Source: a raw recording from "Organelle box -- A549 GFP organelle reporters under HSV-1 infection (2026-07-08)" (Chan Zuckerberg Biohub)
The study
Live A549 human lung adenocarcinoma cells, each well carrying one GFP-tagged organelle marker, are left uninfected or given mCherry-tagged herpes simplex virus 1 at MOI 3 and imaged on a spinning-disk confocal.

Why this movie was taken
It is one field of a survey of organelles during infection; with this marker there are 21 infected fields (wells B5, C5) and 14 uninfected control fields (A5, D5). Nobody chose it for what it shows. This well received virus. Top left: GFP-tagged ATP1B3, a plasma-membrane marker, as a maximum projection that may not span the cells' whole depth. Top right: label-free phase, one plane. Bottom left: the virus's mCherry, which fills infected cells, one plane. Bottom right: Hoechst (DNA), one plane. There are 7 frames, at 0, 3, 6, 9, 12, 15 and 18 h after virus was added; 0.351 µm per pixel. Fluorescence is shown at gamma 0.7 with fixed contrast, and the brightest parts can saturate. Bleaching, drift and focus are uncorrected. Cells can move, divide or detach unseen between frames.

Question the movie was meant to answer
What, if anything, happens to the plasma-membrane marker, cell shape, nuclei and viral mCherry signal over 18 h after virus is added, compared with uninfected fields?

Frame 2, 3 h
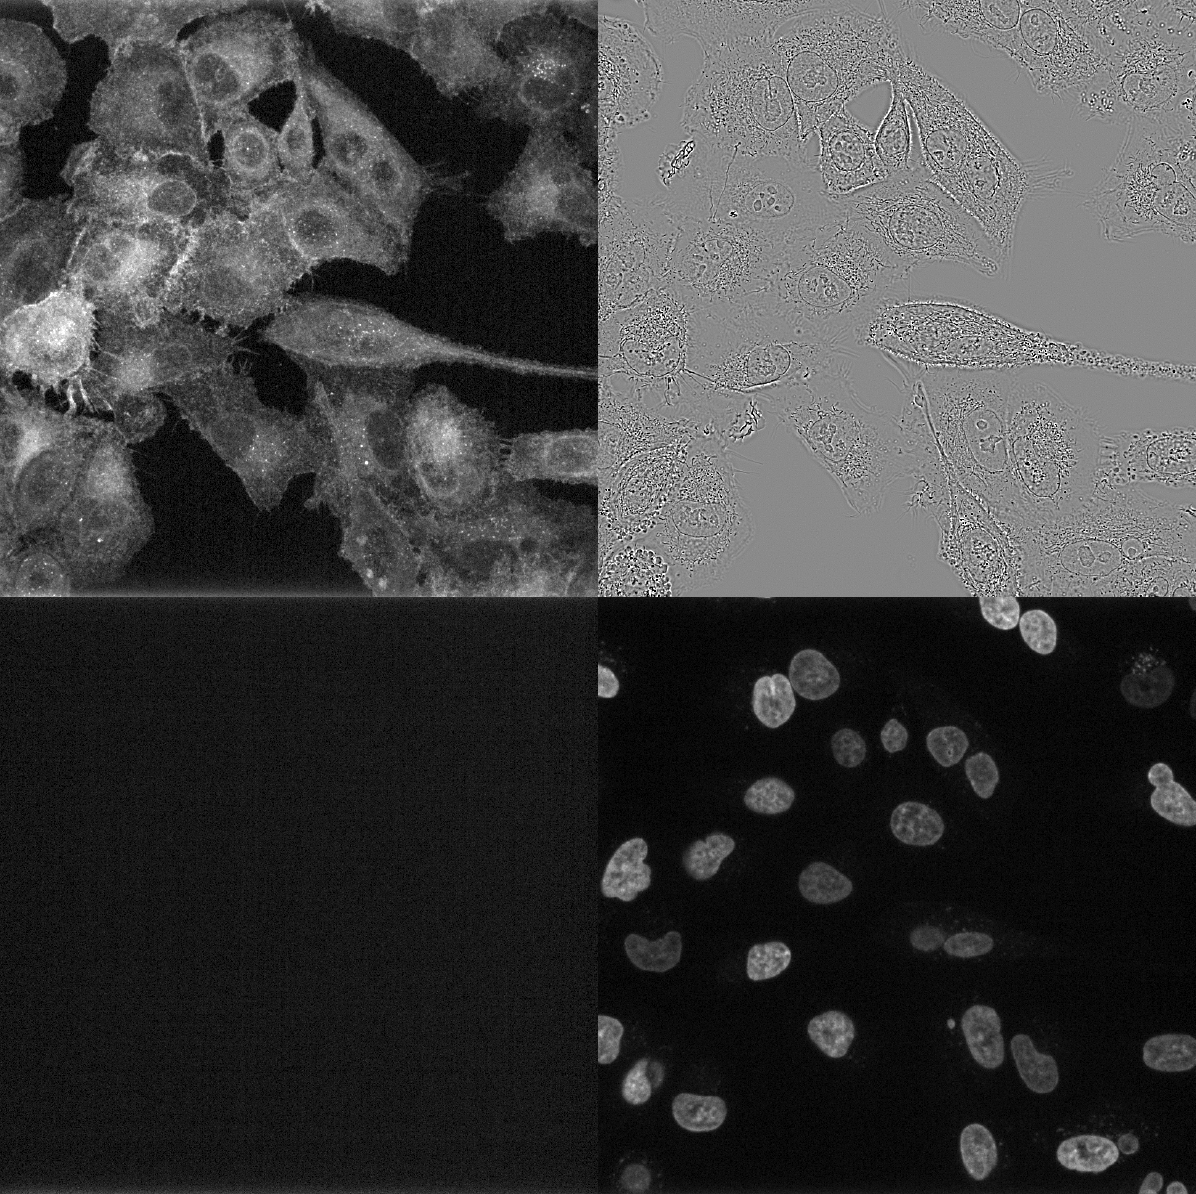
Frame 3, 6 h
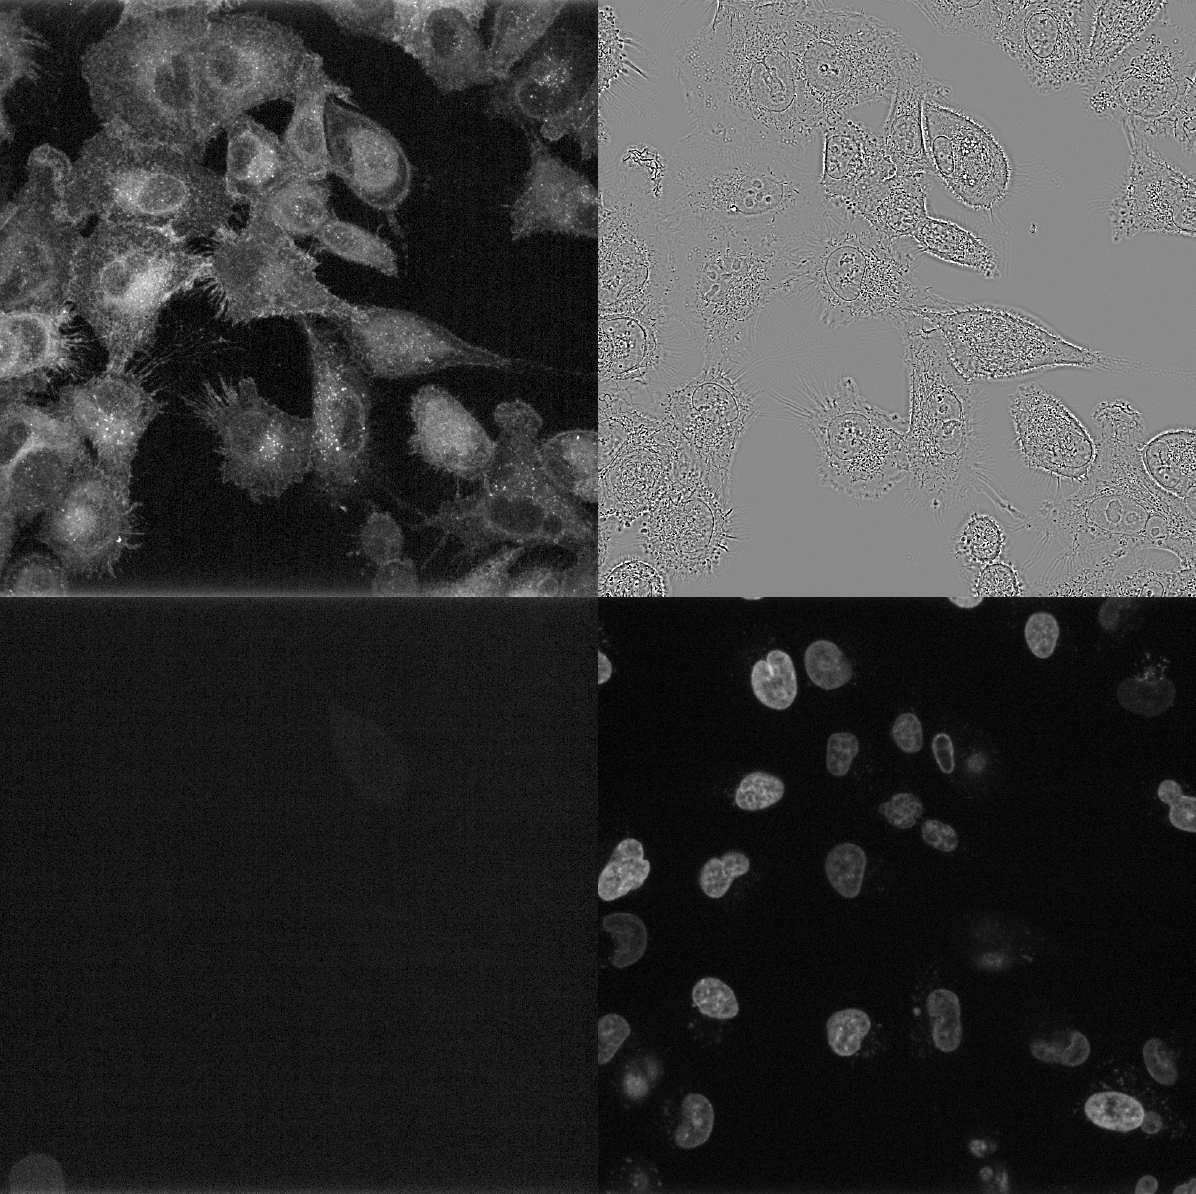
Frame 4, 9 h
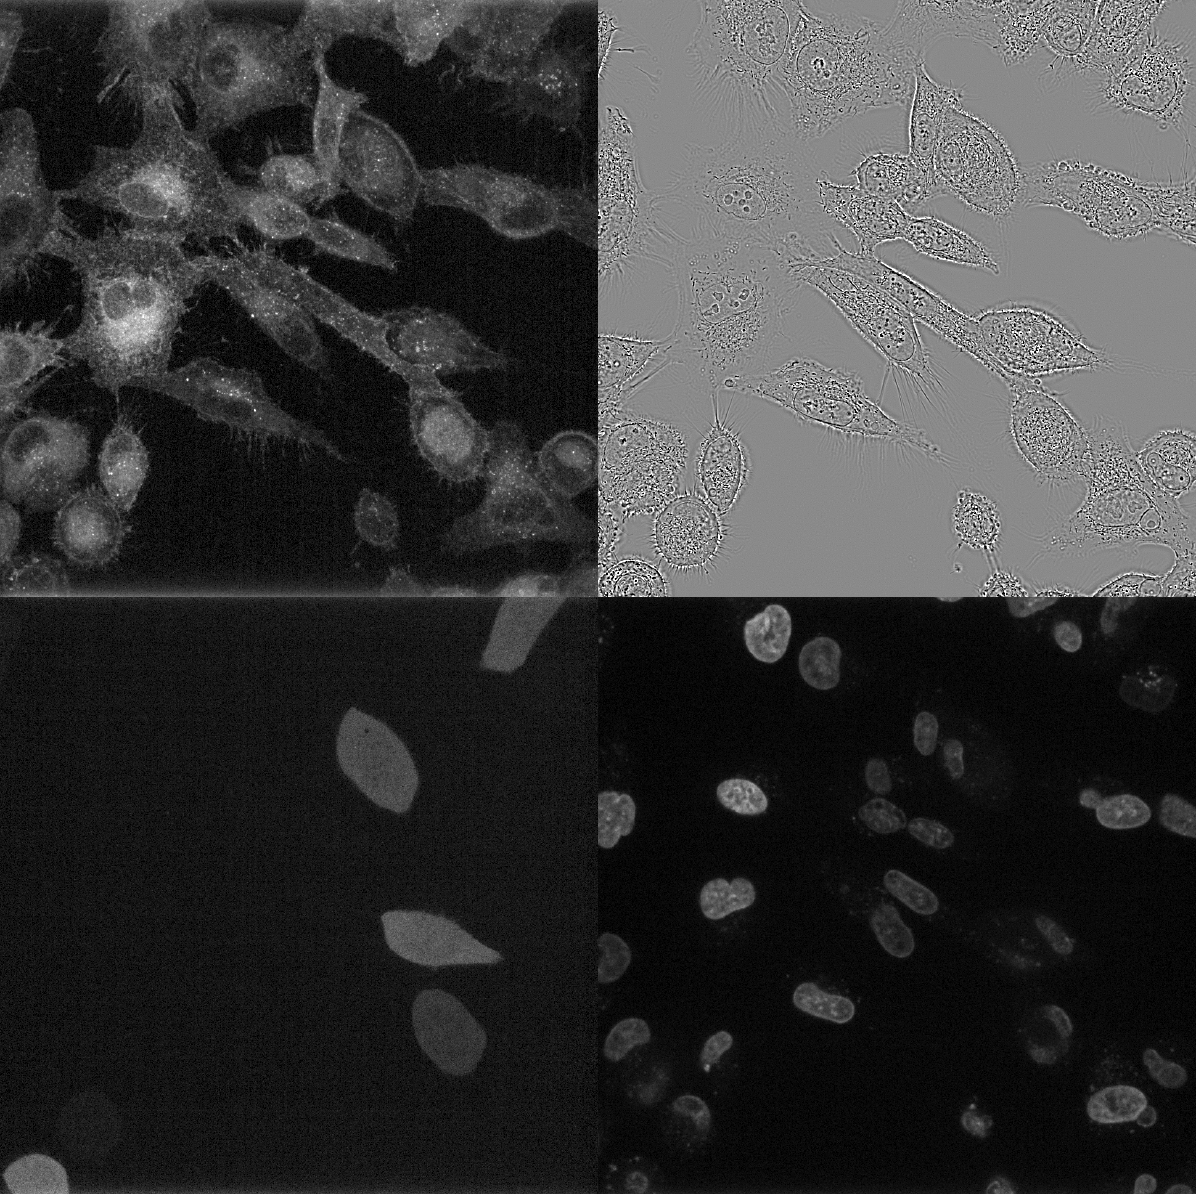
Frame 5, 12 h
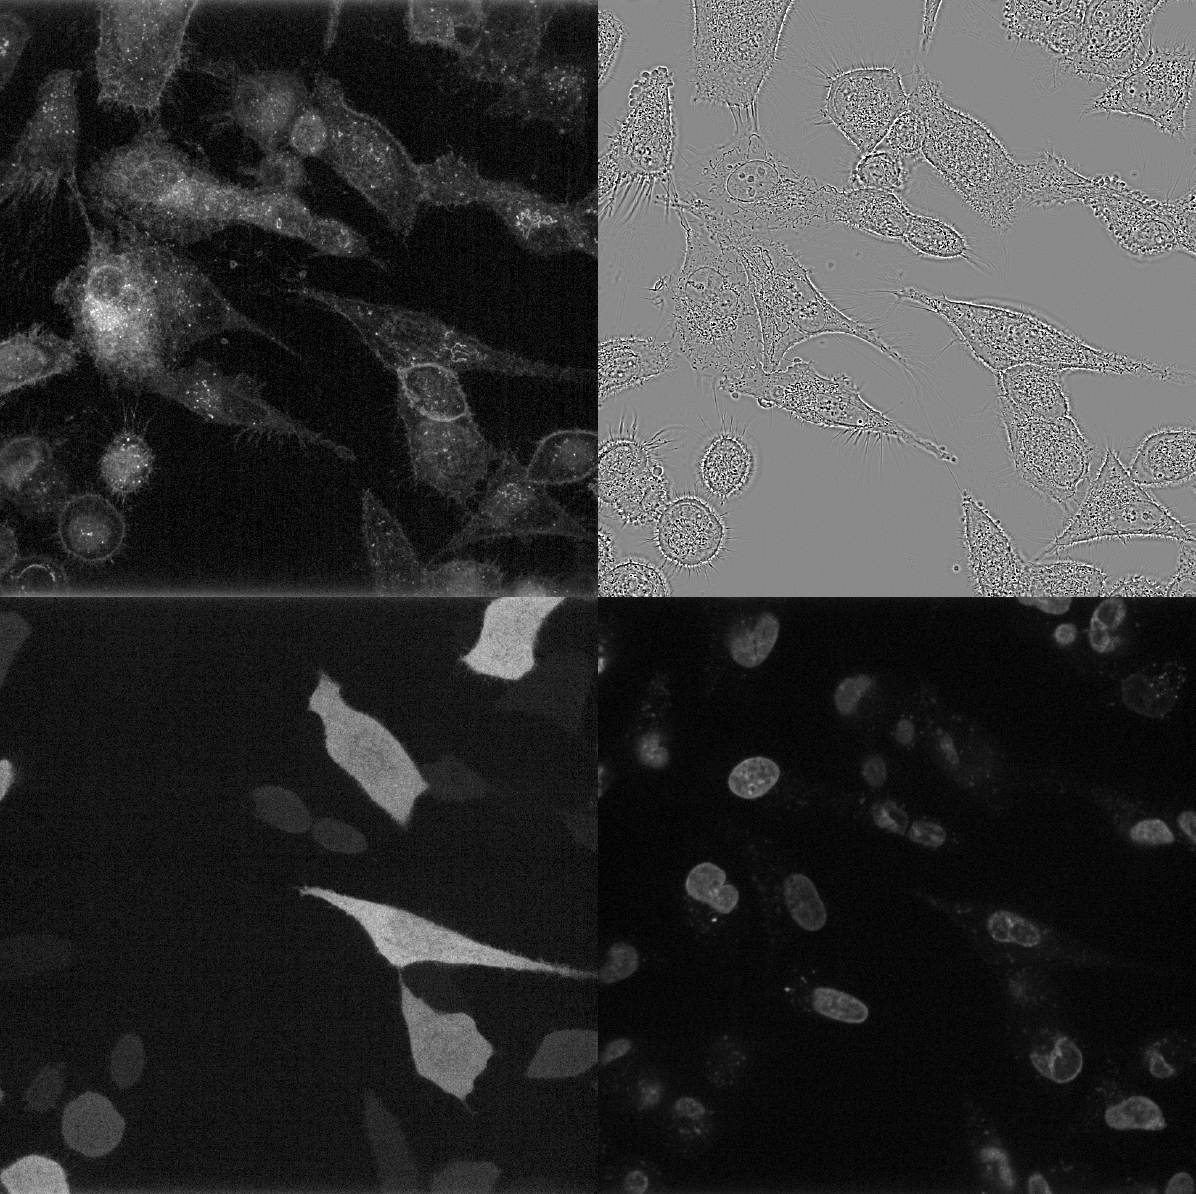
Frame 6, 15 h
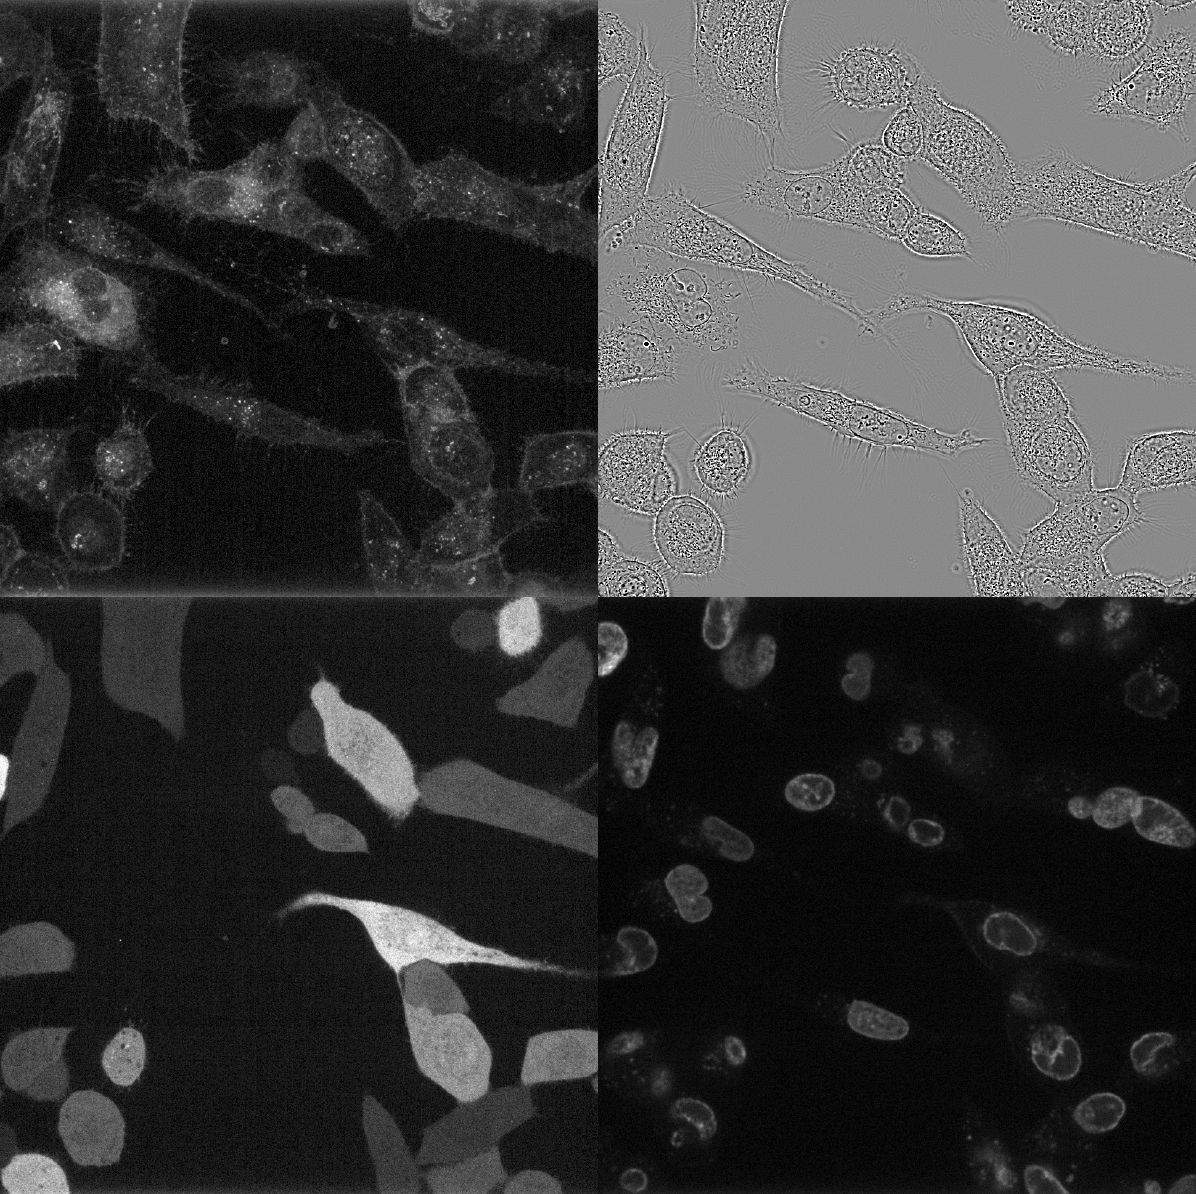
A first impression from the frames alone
Retraction and ATP1B3 loss come before visible viral mCherry. The elongated and oval cells were compact at 6 h, before their mCherry appeared at 9 h. By 9 h ATP1B3 per cell area was about 45% below 0 h, in positive and negative cells alike, while uninfected fields lost about 15–20% and spread. Early viral protein or tegument activity below reporter detection is the likeliest cause. A field-wide signal, such as cytokine, or a toxic component of the inoculum could also act on cells that never express virus. Compaction might therefore predict the next cell to turn positive.

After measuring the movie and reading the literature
Membrane marker fades before the virus reporter shows
In wells given herpes virus, 41 of 42 lung cells still lacking detectable red virus reporter at nine hours had less of a plasma-membrane marker than a typical uninfected cell, but a cell's being compact did not tell whether it would turn red next.

The cause cannot be tested here: the archive lists only uninfected controls, with no inactivated virus or virus-free inoculum. One predicted consequence, that compaction marks the next cell to turn positive, came out unsupported.

What is seen is a loss of ATP1B3-GFP. GFP per cell area falls 46-48% by 9 h in 4 of 4 infected fields and 18% in 2 of 2 uninfected fields, whose integrated signal stays flat because the cells spread. The loss does not wait for visible mCherry. Of cells whose mCherry was indistinguishable from uninfected cells, 33 of 42 at 6 h and 41 of 42 at 9 h were below the uninfected median. Followed from 6 to 9 h, integrated GFP fell in 26 of 27 cells that stayed negative, against 16 of 44 uninfected cells. Cells that turned positive in that interval lost the same share (0.55 vs 0.56 remaining). From 9 to 12 h those turning positive may have lost more (0.55 vs 0.72, p=0.052), so a pure clock is not established.

Retraction is weaker. Cell cover falls in every infected field and rises in both controls, but in tracked negative cells only 18 of 27 shrink from 6 to 9 h (21 of 44 uninfected; p=0.024), and 3 to 6 h is not significant. Their static area does not differ significantly from controls. The two named cells do look compact at 6 h, but both already carried faint mCherry, marginal in the oval. Across infected fields 12 of 18 newly visible objects had mCherry above the uninfected range one frame earlier; 6 did not.

Area before onset was similar in cells about to turn positive and cells that stayed negative (ratios 0.99 and 0.85, wide intervals); low ATP1B3 did not predict either. Only faint mCherry did, consistently.

Most negatives at 9 h are early infected cells: 55 of 96 objects were tracked to positive, 10 stayed negative, 31 were lost. Early infection with loss of host protein is therefore my reading, at about 70%; an inoculum or soluble effect is about 25%. Shutoff of synthesis versus active removal is untested. The maximum projection could dim taller cells; area-matched infected cells are still dimmer, but area only approximates height, so part of the fall may be geometric.

The nearest opened paper, PMC5676043, tracked tagged host proteins lost in single HSV-1-infected cells. What is left as new is ATP1B3 loss of similar size in reporter-negative and reporter-positive cells, in four fields from two wells. Proteomic tables I could not open may already list ATP1B3.

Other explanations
1. Inoculum, medium or secreted factor acting on every cell (about 25%). For: loss is largely independent of mCherry, which meets the first half of the reader's own refutation test. Against: most negatives later turn positive; in B5_11 at 6 h only 1 of 27 objects exceeds threshold, yet GFP per area is already -31%, so a signal from reporter-positive neighbours is unlikely. Decisive test (UV-inactivated virus, virus-free inoculum) cannot be run here.

2. Geometry in the maximum projection: taller cells separate top and bottom membranes and may leave the projected depth, dimming GFP without protein loss (could contribute; about 5% as whole cause). Against: area-matched bins at 9 h, infected 91/103/107/121 vs uninfected 194/143/206/201; decline reaches about -75% by 18 h. Area is an imperfect proxy for height, and the 3D stacks are not available, so a part remains untested.

3. Bleaching, display or focus (<3%): integrated GFP nearly flat in controls at the same cadence and contrast; saturation at most 0.13% of GFP pixels in the main movie. Hoechst falls in all movies and was not used for the claim.

4. Selective loss of bright cells: unlikely; main-movie nuclear objects 25-29 throughout, and tracked cells themselves dim.

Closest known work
Nearest: PMC5676043 (passages read). Live tracking of 400 YFP-tagged host proteins in single HSV-1-infected cells; SUMO2 and RPAP3 fall (SUMO2 from about 2 h) and depend on ICP0; reporter lag 5 ± 1.7 h. Same: a tagged host protein lost after infection with asynchronous reporter onset. Differs: nuclear or cytosolic hits, CFP-positive and CFP-negative cells plotted separately; ATP1B3 did not appear in the passages returned. What is left as new: ATP1B3-GFP loss of similar size in reporter-negative and reporter-positive A549 cells.

PMC7539533 (passages read): HSV-1 proteome time course and surface profiling at 6 h, pUL56-GOPC. Bulk HaCaT, no imaging; supplementary tables that may list ATP1B3 could not be read.

PMC7948757 (passages read): ICP0/gC reporter virus; morphology starts to change at stage 2, rounding usual at stage 3 when gC-mCherry appears. Same: shape change around or before a late reporter. Differs: fibroblasts, no ATP1B3.

PMC6249643 (passages read): label-free HSV-1 cytopathic effect from 8-10 h in HeLa.

PMC10374626 (passages read): cell size does not correlate with HSV-1 gene expression in HeLa; agrees with size being a poor predictor. Infected cells' neighbours change, which keeps the bystander rival alive.

PMC13644772 (passages read): pUL56 removes neuronal ion channels; no ATP1B3 passage.

PMC5671993 and PMC4848596 (abstracts only): reporter onset spread over 3 h; herpesvirus host shutoff.

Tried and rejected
Compaction and low ATP1B3 as predictors of the next positive cell: not supported. A first GFP-threshold mask filled enclosed gaps and overstated cover; replaced and checked by phase only. An earlier rougher count of newly visible objects was redone with a per-object null and exclusion of overlap with already-positive cells: 12/18. Within-field correlations of mCherry with GFP: 1 of 8 significant (C5_4 9 h, rho 0.50, positive); with area: 1 of 8 (B5_11 9 h, rho -0.58). Positive cells at 9 h are smaller than negative (ratio 0.81, CI 0.66-0.99) but not at 12 h (0.88, CI 0.70-1.10). At 6 h mCherry-negative infected cells are, if anything, larger than uninfected (6766 vs 5544 px, p=0.09), and C5_4 and C5_0 negatives show no steady area decline: against early retraction. Dimmer Hoechst before onset (6 h 71 vs 123, p=0.02; 9 h 78 vs 156, p=0.04) may be focus. Segmentation splits some cells with paired or lobed nuclei, so object counts are not exact cell counts.

